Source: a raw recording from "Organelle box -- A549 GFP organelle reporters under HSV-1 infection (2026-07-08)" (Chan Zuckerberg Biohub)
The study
Live A549 human lung adenocarcinoma cells, each well carrying one GFP-tagged organelle marker, were left uninfected or infected with mCherry-tagged herpes simplex virus 1 (HSV-1) at MOI 3 and imaged on a spinning-disk confocal every 3 h.

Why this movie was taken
It is one of 18 uninfected control fields (wells A4, D4) for the peroxisome marker PEX3, collected alongside 32 infected fields (wells B4, C4). No virus was added here. Top left: GFP-PEX3 (peroxisomes), the archive's maximum projection, which may not span the cells' whole depth. Top right: label-free phase reconstructed from brightfield, one plane. Bottom left: viral mCherry channel, one plane. Bottom right: Hoechst (DNA), one plane. Seven frames, at 0, 3, 6, 9, 12, 15 and 18 h after virus was added to the infected wells; 0.351 µm per pixel. Fluorescence is shown at gamma 0.7 with fixed contrast, and the brightest parts can saturate. Bleaching, drift and focus are uncorrected. Cells can move, divide or detach unseen between frames; fields of one well may overlap and are not independent replicates. The field was not chosen for what it shows and may be uneventful.

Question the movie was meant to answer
Without virus, what do the peroxisome marker, cell shape, nuclei and mCherry channel look like over 18 h, and does anything change?

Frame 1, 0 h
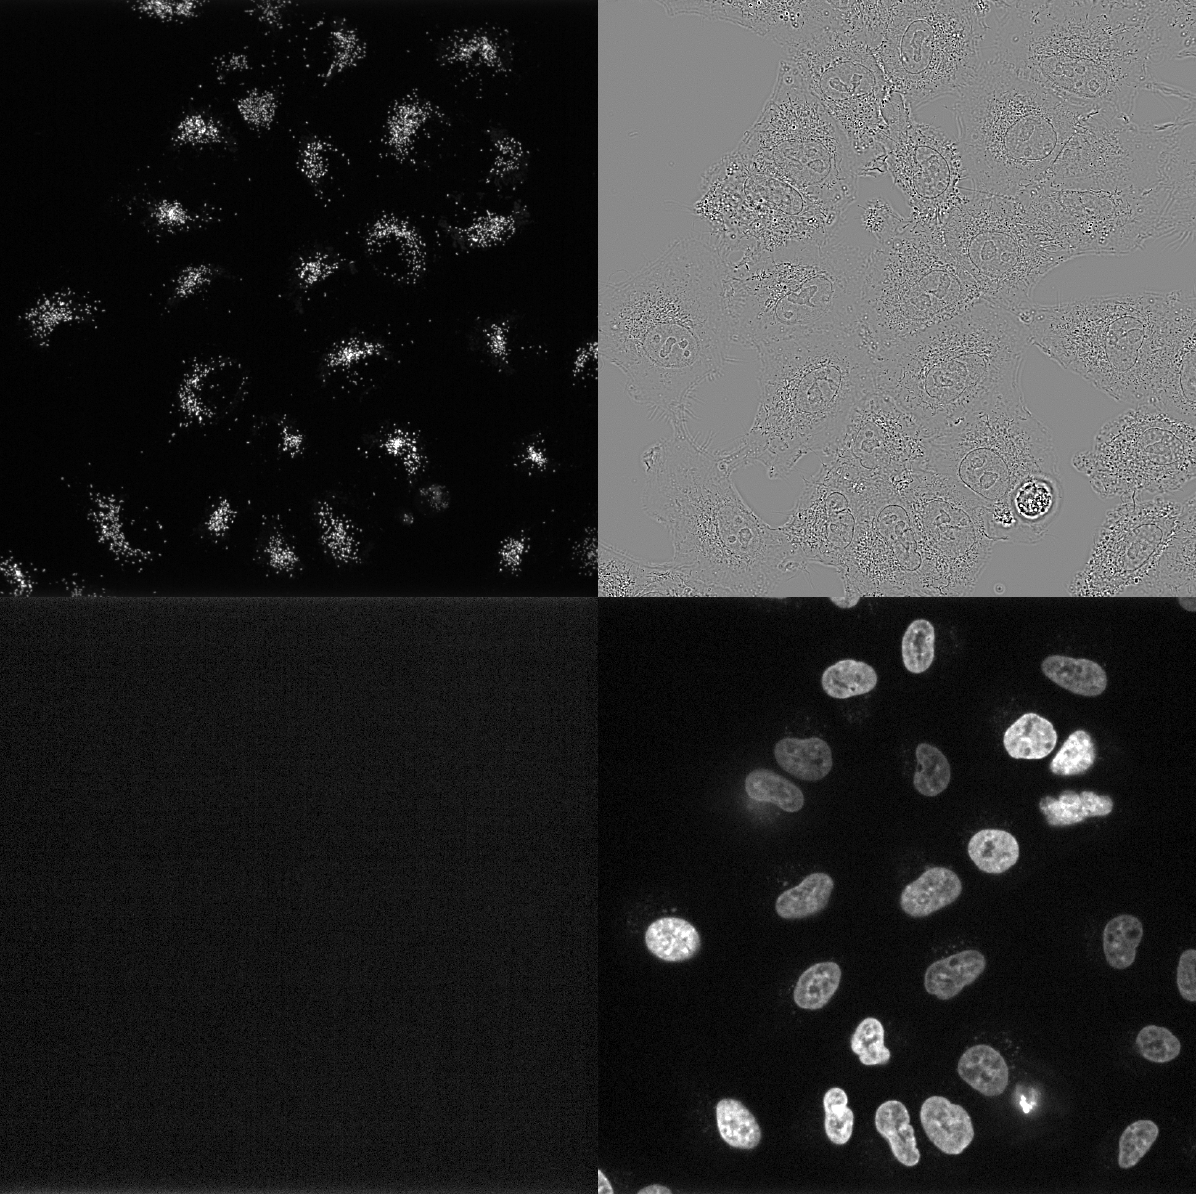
These A549 lung carcinoma cells form a subconfluent, spread sheet, and GFP-PEX3 marks their peroxisomes. PEX3 sits in the peroxisomal membrane, where it docks PEX19 carrying newly made membrane proteins. The organelles themselves oxidise very-long-chain fatty acids, make ether-lipid precursors, break down peroxide and host some antiviral signalling through MAVS. In other work, herpesviruses increased peroxisome numbers, so this virus-free field tests what the cells do with culture and imaging alone.

At the start, nearly every cell holds many discrete peroxisomes, gathered in a cap or crescent on one side of the nucleus, with stragglers further out. Microtubule transport toward the centrosome probably biases them there, though microtubules are unlabelled. Most nuclei are interphase, with smooth oval outlines and nucleoli that exclude Hoechst; a few are lobed or irregular. Their differing Hoechst brightness could reflect DNA content, compaction, dye uptake or focus.

One cell low in the field has rounded up, with small, intensely compacted DNA and only faint, diffuse PEX3 signal. The granular blebs beside it favour death over mitosis, but one frame cannot settle that. The mCherry channel shows only background, as expected without virus.

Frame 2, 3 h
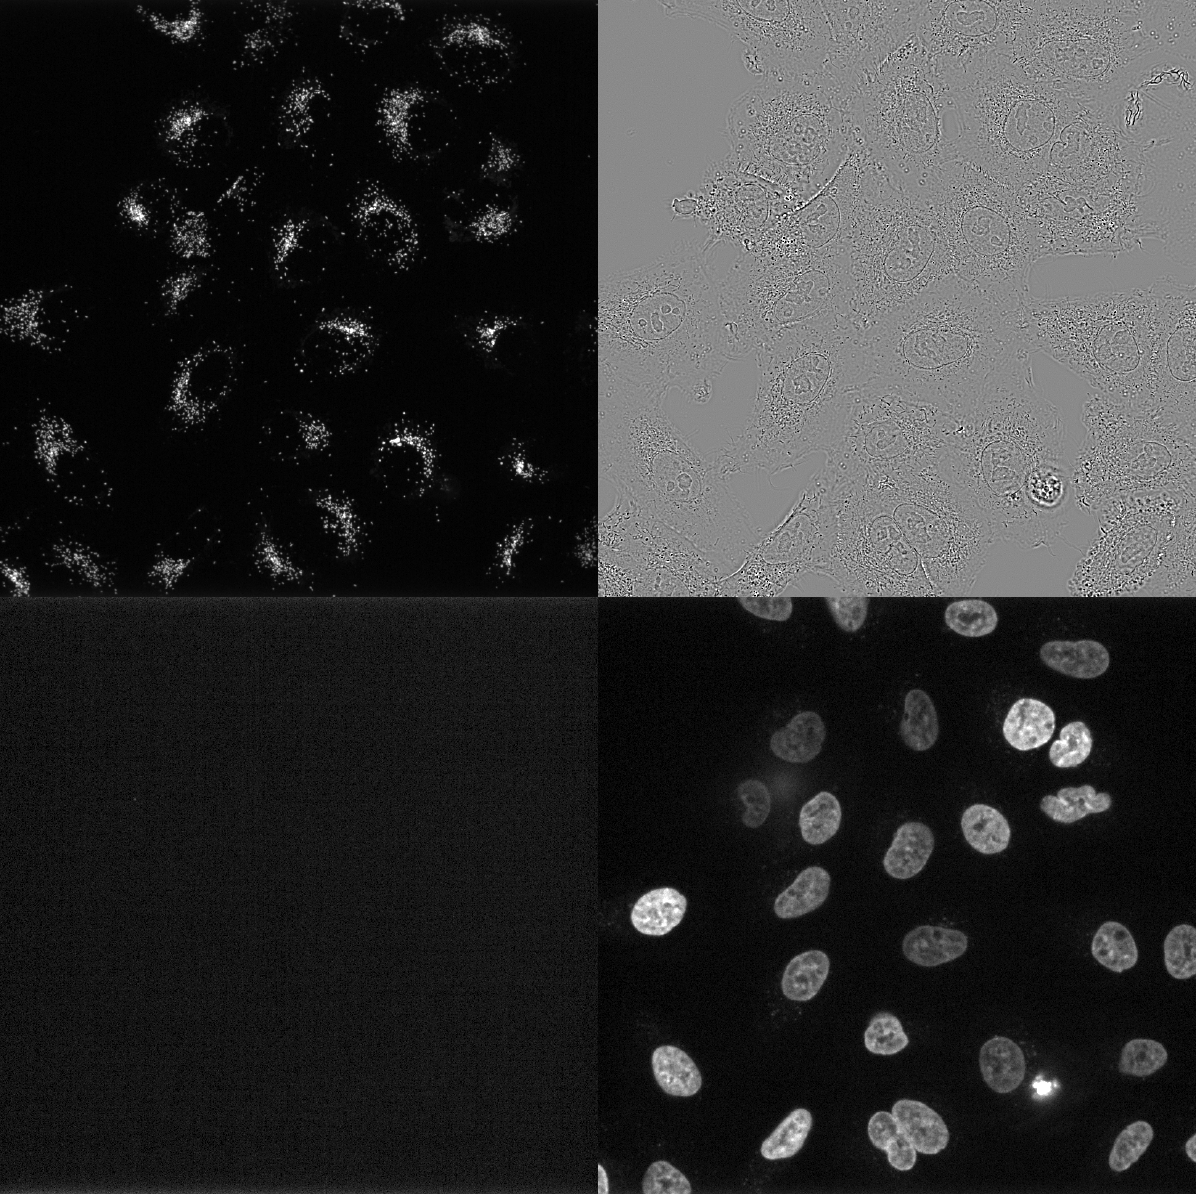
Without virus, the cells mainly crawl and rearrange, some much faster than others. Most nuclei shift by less than a nuclear length, but one cell from the upper sheet has apparently crossed about 50 µm in 3 h and now sits beside the granular cell at left-centre. Its long, thin tail still points back along its path, with a string of peroxisomes in it. Near the lower edge another cell stretches into the neighbouring gap while its pinched nucleus becomes a smoother oval. Actomyosin-driven migration probably explains both, with soft nuclei deforming as cells squeeze past one another. The strongly lobed nucleus at upper right keeps its shape, so its lobes are not a division in progress; 3 h is too short to show whether they last. No mitotic figures are visible, though a brief division could fall between frames.

Peroxisomes travel with their cells and stay as discrete puncta in one-sided caps, some of them opening into wider arcs around the nucleus. PEX3 gives no clear sign of proliferation or loss.

The rounded cell still has compacted, irregular DNA and almost no PEX3 signal after 3 h. It has neither divided nor respread, which strengthens the case for death, though the cause is unknown. mCherry remains at background.

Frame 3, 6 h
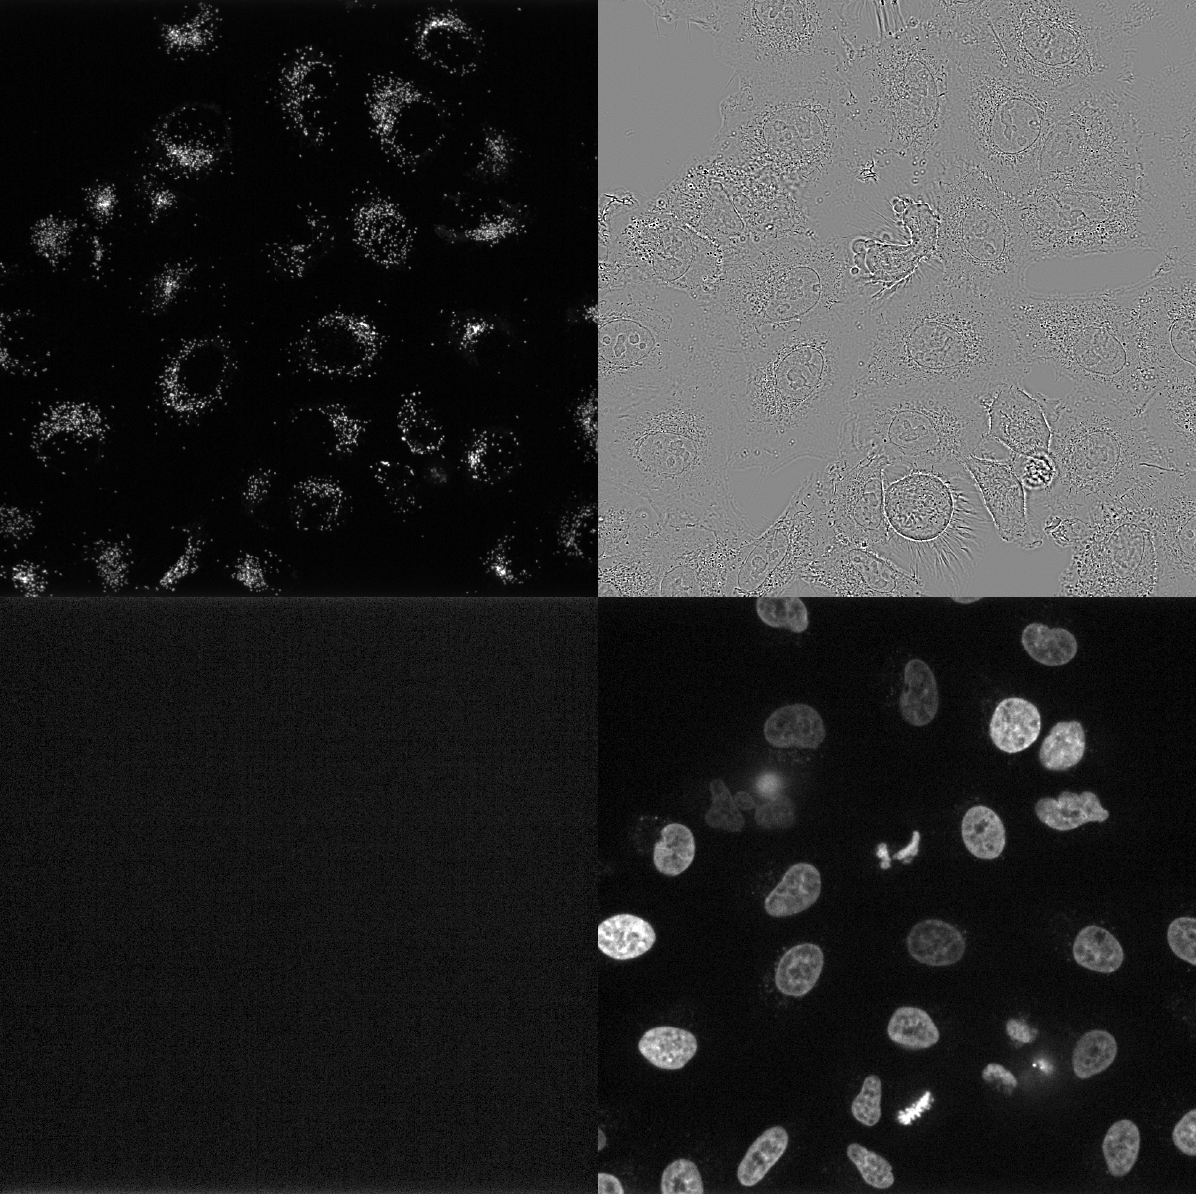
The uninfected cells are now visibly cycling. Low in the field, a rounded cell holds its chromosomes in a metaphase plate, while retraction fibres keep it tethered where it withdrew its spread edge. To its right, a cell that was interphase at 3 h has apparently divided: two small, angular daughters carry compact, still irregular chromatin, as expected around telophase or early G1. At left-centre a single dim nucleus has become two lobed ones with a small satellite, and its PEX3 cap has become two groups, so another division probably finished unseen.

The metaphase cell's peroxisomes are scattered around its chromosomes rather than capped, probably because mitosis reorganises the microtubules that gather them. In HEK293 and HeLa cells they cluster at the spindle poles (PMC2633614), which is not obvious here. Daughters at both division sites contain discrete PEX3 puncta, so they inherited existing organelles.

Near the centre, another former interphase cell has contracted and blebbed, with two unequal masses of dense DNA. Late, possibly abnormal division is plausible, since dividing cells often bleb, but death remains possible.

The fast migrant has crossed another 50 µm or so, to the left. The older rounded cell persists with dimmer, fragmented DNA, supporting death, although focus may contribute. A second, out-of-focus DNA mass over granular cytoplasm at left-centre may be another dying cell. mCherry stays at background.

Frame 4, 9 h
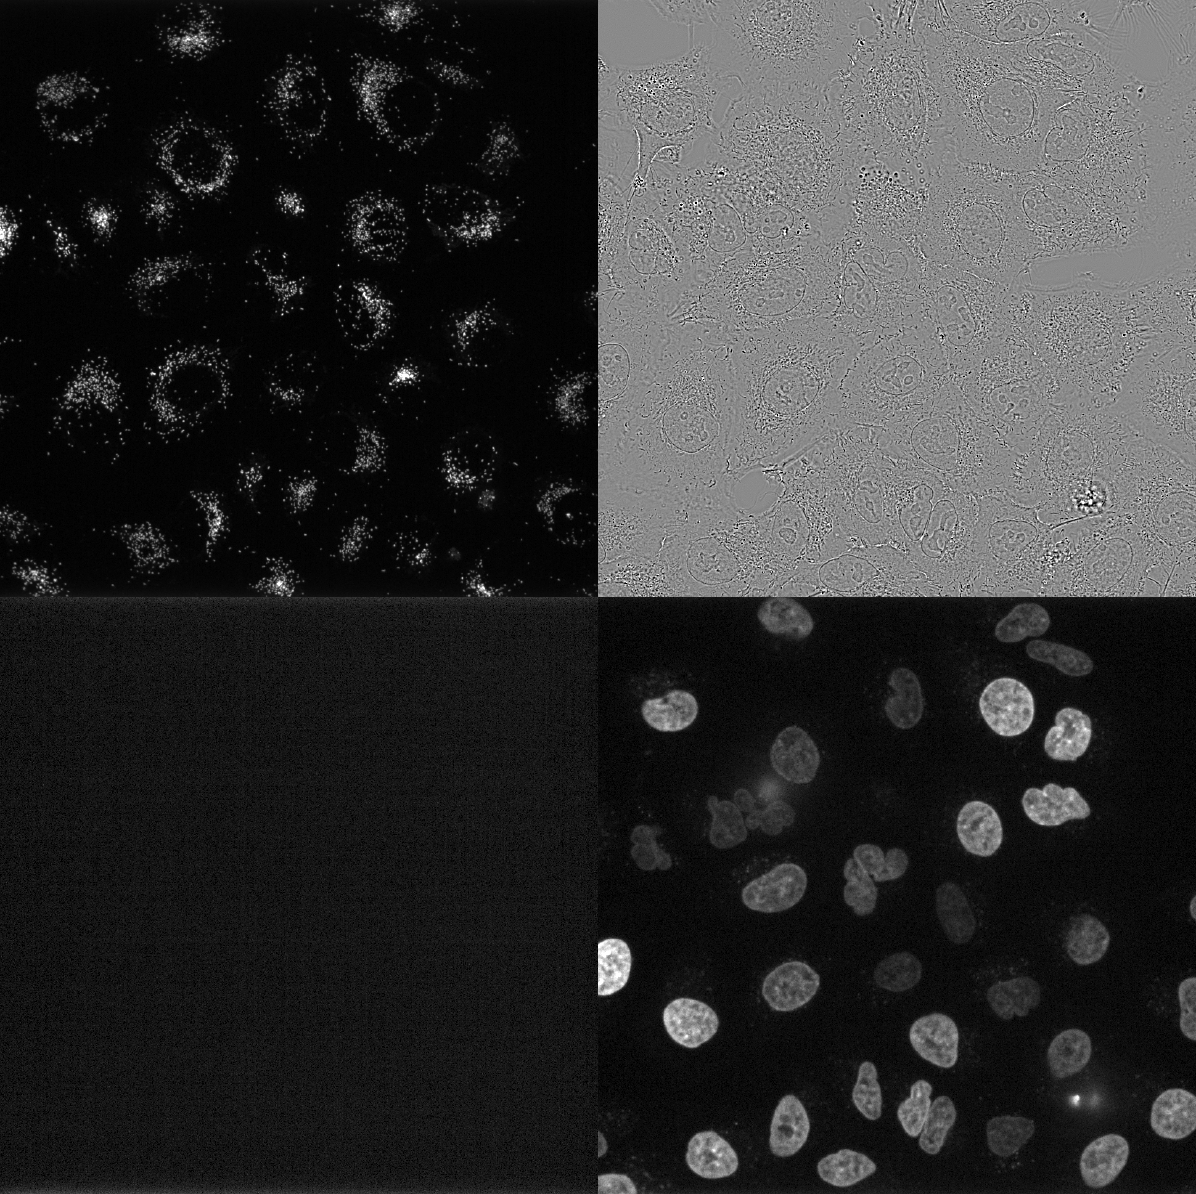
The cells that were in mitosis have finished dividing, and their progeny are respreading. The metaphase plate has resolved into two adjacent nuclei, so anaphase and nuclear re-formation took less than 3 h. The blebbing central cell has survived with two flattened, decondensed, lobed nuclei, which favours division over death. These nuclei abut and share one PEX3 group, while a granular patch just above them holds its own tight PEX3 cluster without detectable DNA. Chromosome sets may therefore have stayed together in one binucleate cell while an anucleate fragment pinched off; a nucleus outside the imaged plane cannot be excluded.

The two telophase daughters have separated and flattened, and their larger nuclei look dimmer as chromatin spreads out. Lobing in several daughters may reflect uneven envelope reassembly or segregation errors. Near the centre, one dim nucleus has been replaced by two smaller ones, and at upper right another single nucleus has become a pair, suggesting two more divisions between frames.

Daughters keep discrete PEX3 puncta, some gathered in tight clusters beside the nucleus, probably as interphase microtubules reorganise.

A granular cell at left has apparently crawled about 50 µm, trailing a tail, and spreading cells have narrowed gaps. The condensed remnant has shifted but persists; mCherry remains at background.

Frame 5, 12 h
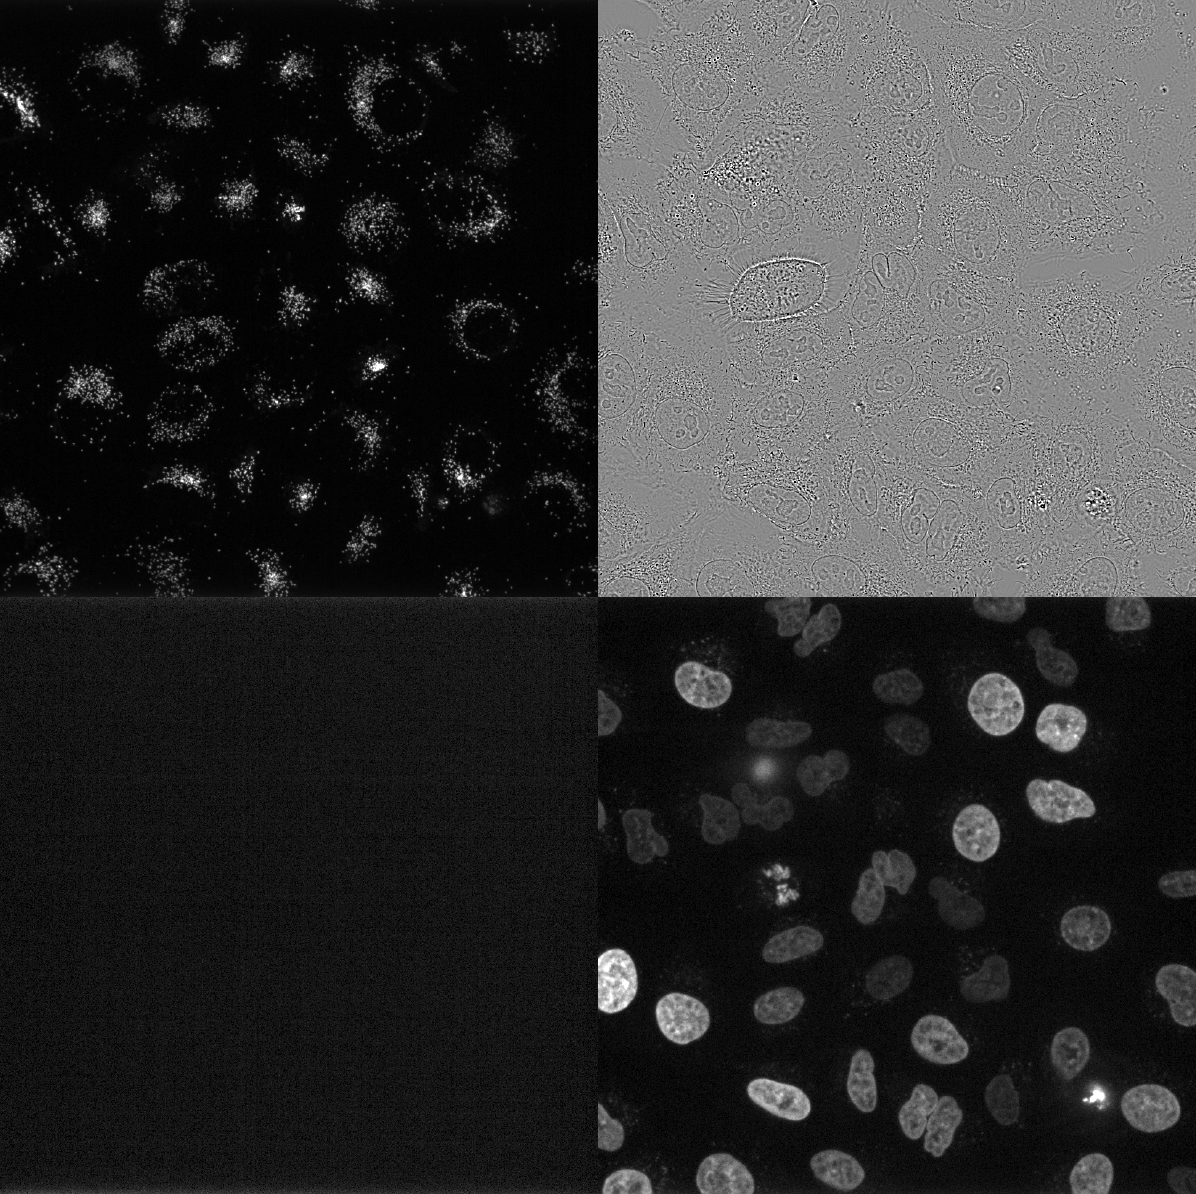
Cell-cycle progress now dominates this uninfected field. Near the centre-left, a cell that was interphase at 9 h has rounded behind retraction fibres, and its chromosomes are condensed in irregular clumps without a clean plate. This fits prometaphase, though misaligned chromosomes are possible. Its peroxisomes surround the chromosomes as separate puncta.

At four other places, including just below this cell and along the upper field, a single nucleus has become an adjacent pair, so mitosis probably ran to completion within the 3 h gap. The former PEX3 ring or cap at each site is now two groups, one beside each daughter. Cells therefore appear to share out existing peroxisomes, with no clear per-cell increase.

Nearby cells have spread into the lower gap. The lobed upper-right nucleus has become smoother as it enlarges, so its lobes are reversible; envelope shape probably responds to changing forces. Beside the binucleate-looking central pair, the tight PEX3 cluster still has no detectable nucleus. The condensed remnant persists, and mCherry stays at background.

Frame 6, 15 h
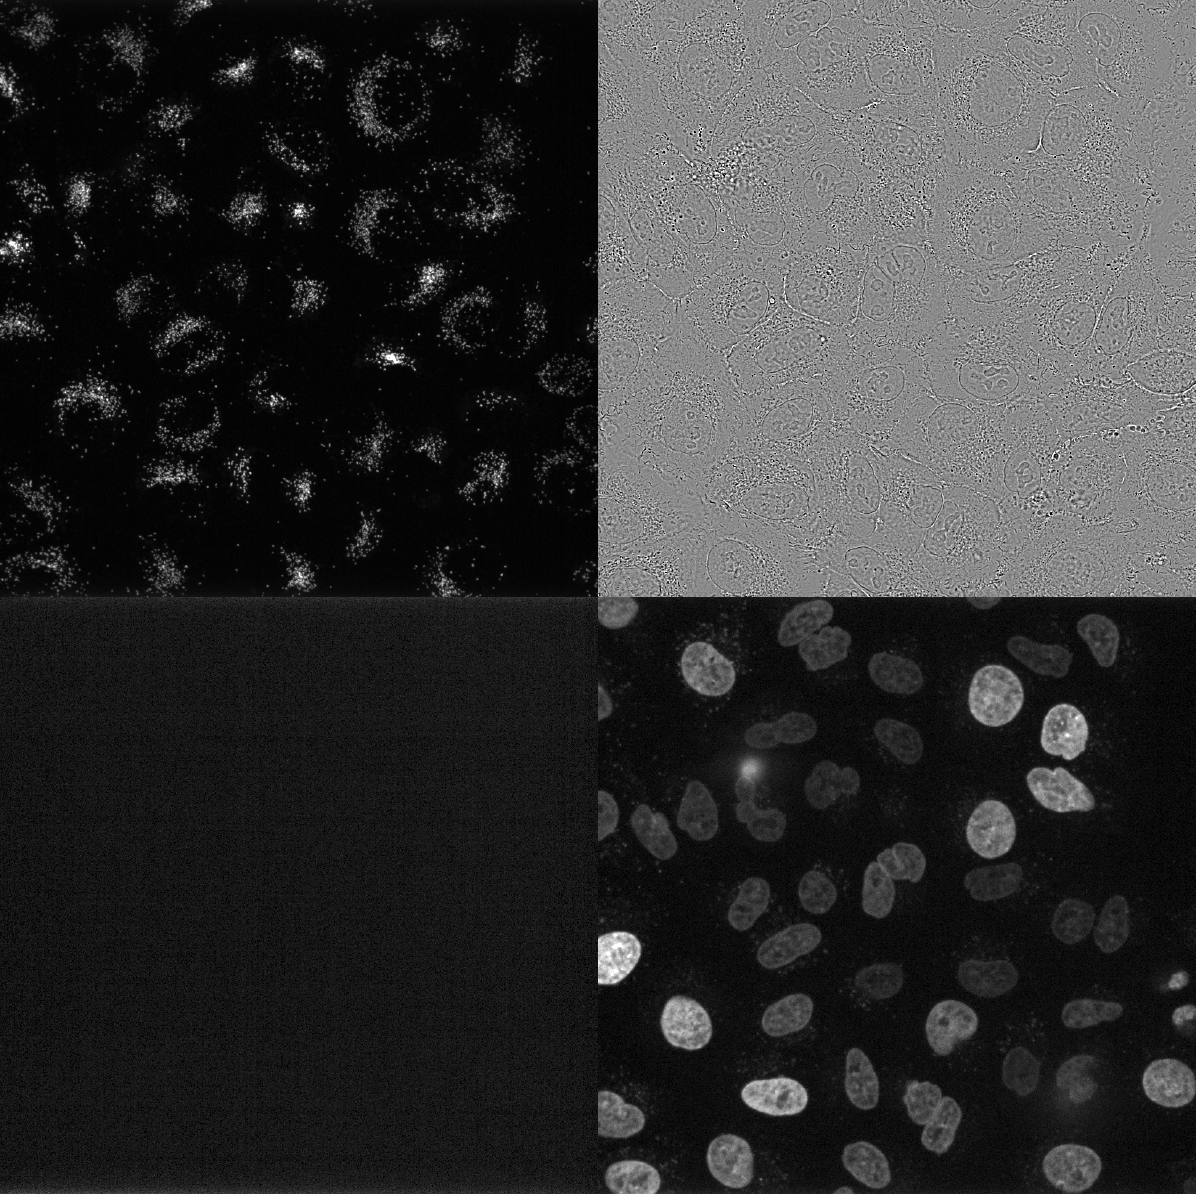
The uninfected cells keep dividing and filling the sheet. The clumped-chromosome cell at centre-left has produced two separate, similar-sized nuclei and respread in under 3 h, so the scattered chromosomes at 12 h were probably ordinary prometaphase, although small segregation errors could escape notice. Its PEX3 ring is now two groups, one per daughter. At mid-right, one nucleus within a PEX3 ring has become a dimmer pair, consistent with a division between frames. At the right edge, two rounded cells with small, compact chromatin, each with peroxisomes, look like telophase or early G1 sisters.

Several formerly indented nuclei are now smoother ovals, probably as young nuclei expand and their cells flatten, while others stay lobed. Cells have also spread into the remaining gaps.

The condensed DNA low at right is no longer in focus; only haze lies over a nearby nucleus, so the remnant may have lifted, moved or been engulfed. The separate hazy DNA mass at left-centre persists.

Resolved PEX3 puncta in the field have risen to about 1.7 times their 0 h number, but nuclei have risen at least as much. Peroxisome number therefore seems to keep pace with growth, though crowded puncta are undercounted and incoming cells contribute. mCherry remains at background.

